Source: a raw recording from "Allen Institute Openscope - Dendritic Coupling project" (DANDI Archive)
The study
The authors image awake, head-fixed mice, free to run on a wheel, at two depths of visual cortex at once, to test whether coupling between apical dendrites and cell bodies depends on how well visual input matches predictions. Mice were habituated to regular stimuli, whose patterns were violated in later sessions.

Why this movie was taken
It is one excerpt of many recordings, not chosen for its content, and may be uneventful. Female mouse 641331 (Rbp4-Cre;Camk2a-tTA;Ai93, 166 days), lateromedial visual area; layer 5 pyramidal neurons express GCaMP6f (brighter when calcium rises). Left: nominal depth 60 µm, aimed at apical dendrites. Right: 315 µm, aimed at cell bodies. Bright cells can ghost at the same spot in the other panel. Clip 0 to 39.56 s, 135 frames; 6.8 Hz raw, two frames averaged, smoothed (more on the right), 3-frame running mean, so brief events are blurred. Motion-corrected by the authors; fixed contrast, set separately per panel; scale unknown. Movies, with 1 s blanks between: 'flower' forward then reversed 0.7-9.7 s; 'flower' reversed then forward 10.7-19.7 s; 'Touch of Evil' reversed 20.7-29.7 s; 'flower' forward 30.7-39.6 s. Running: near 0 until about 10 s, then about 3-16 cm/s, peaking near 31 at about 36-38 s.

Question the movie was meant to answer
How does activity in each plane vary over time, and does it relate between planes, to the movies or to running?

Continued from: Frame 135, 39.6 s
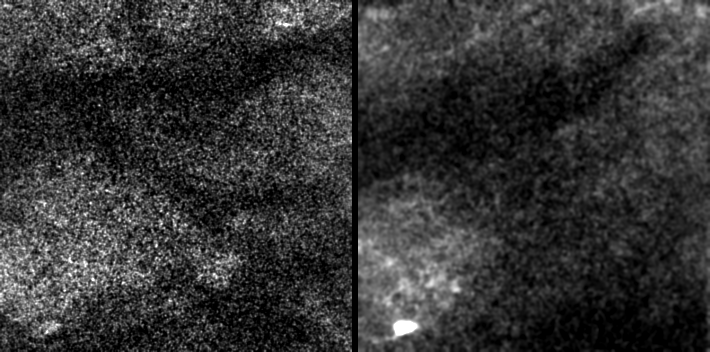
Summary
Layer 5 pyramidal neurons receive feedback input on tufts near the surface and integrate it with input nearer the soma. GCaMP6f reports calcium from spiking and dendritic events. In this clip resolved activity was sparse and mostly staggered. The isolated deep structure was bright at the start, peaked again around 5.3 s, and had a bout of about six seconds from 10.6 s. After a weak rise around 18.3-18.9 s, no strong bout followed. Thin tuft branches filled more briefly, at about 7.7, 10.0, 13.0-13.6, 20.4, 23.0 and 37.2 s; those at 10.0 and 20.4 s were the same segment. This fits dendritic or backpropagating spikes, which calcium imaging alone cannot separate. Deep elements sometimes fired together: three in the cluster at 15.6-15.9 s, and three across the plane at 21.8-22.1 s. Others fired alone: the lower-border element from 18.3 s and again from 38.7 s, and an outer-side neuron from about 29.2 to 31 s. One compact spot across the vessel shadow fired at least six times. Diffuse brightness was not flat. It rose in both planes from a low near 2 s to a peak around 21-24 s, then fell. Vessel shadows brightened too, so part is background, but the tissue-shadow difference also grew, more in the deep plane.

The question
The movie answers this partly. It shows clearly that activity varies in both planes, through brief branch events and longer deep bouts. It does not establish a relation between planes. The closest match was at 23.0-23.3 s, when a tuft branch, a branched deep process and a cluster spot rose and fell together, but this happened once among many possible pairings. The 13.0 s tuft event occurred while the isolated structure was already bright, with no new deep partner. Superficial spots at the positions of the brightest deep elements are probably ghosts, including that above the 29.5 s neuron. Missing somata do not mean uncoupled tufts: in V1, nearly all layer 5 tuft events had somatic counterparts (PMC6974354), and many parent somata may lie outside this plane. No consistent link to the movies or running appeared. Tuft events occurred at rest (7.7 s) and near peak running (37.2 s). The diffuse rise began before running, was highest during "Touch of Evil" at 10-15 cm/s, and did not return at about 31 cm/s. With few repeats, and running overlapping most movies, weak effects cannot be excluded.

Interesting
First, two tuft branches converging in a fork filled together at 13.0-13.6 s. They probably share a parent and a regenerative event; I am fairly confident of the shared event, but not of its origin. Faster imaging along the traced branch to its trunk, with somatic recording, could show whether calcium rises first in the tuft or the soma.

Second, the slow diffuse change in both planes could be weak population activity, out-of-focus fluorescence, stray light or axial movement. In another recording of this mouse, at rest, the background also wandered but the tissue-shadow difference stayed steady, so part of the change here may be neural or movement-related. Confidence is low. A calcium-independent red marker, with repeated movies at rest and running, would separate these.

Third, a process beside the border element brightened at 29.2 s, then faded with it by 30.4 s, suggesting that dendrite and spot belong to one neuron. Confidence is moderate, because refocusing contributes. A structural stack or single-cell labelling would test continuity, and show whether the compact spot is a soma or a trunk in cross-section.

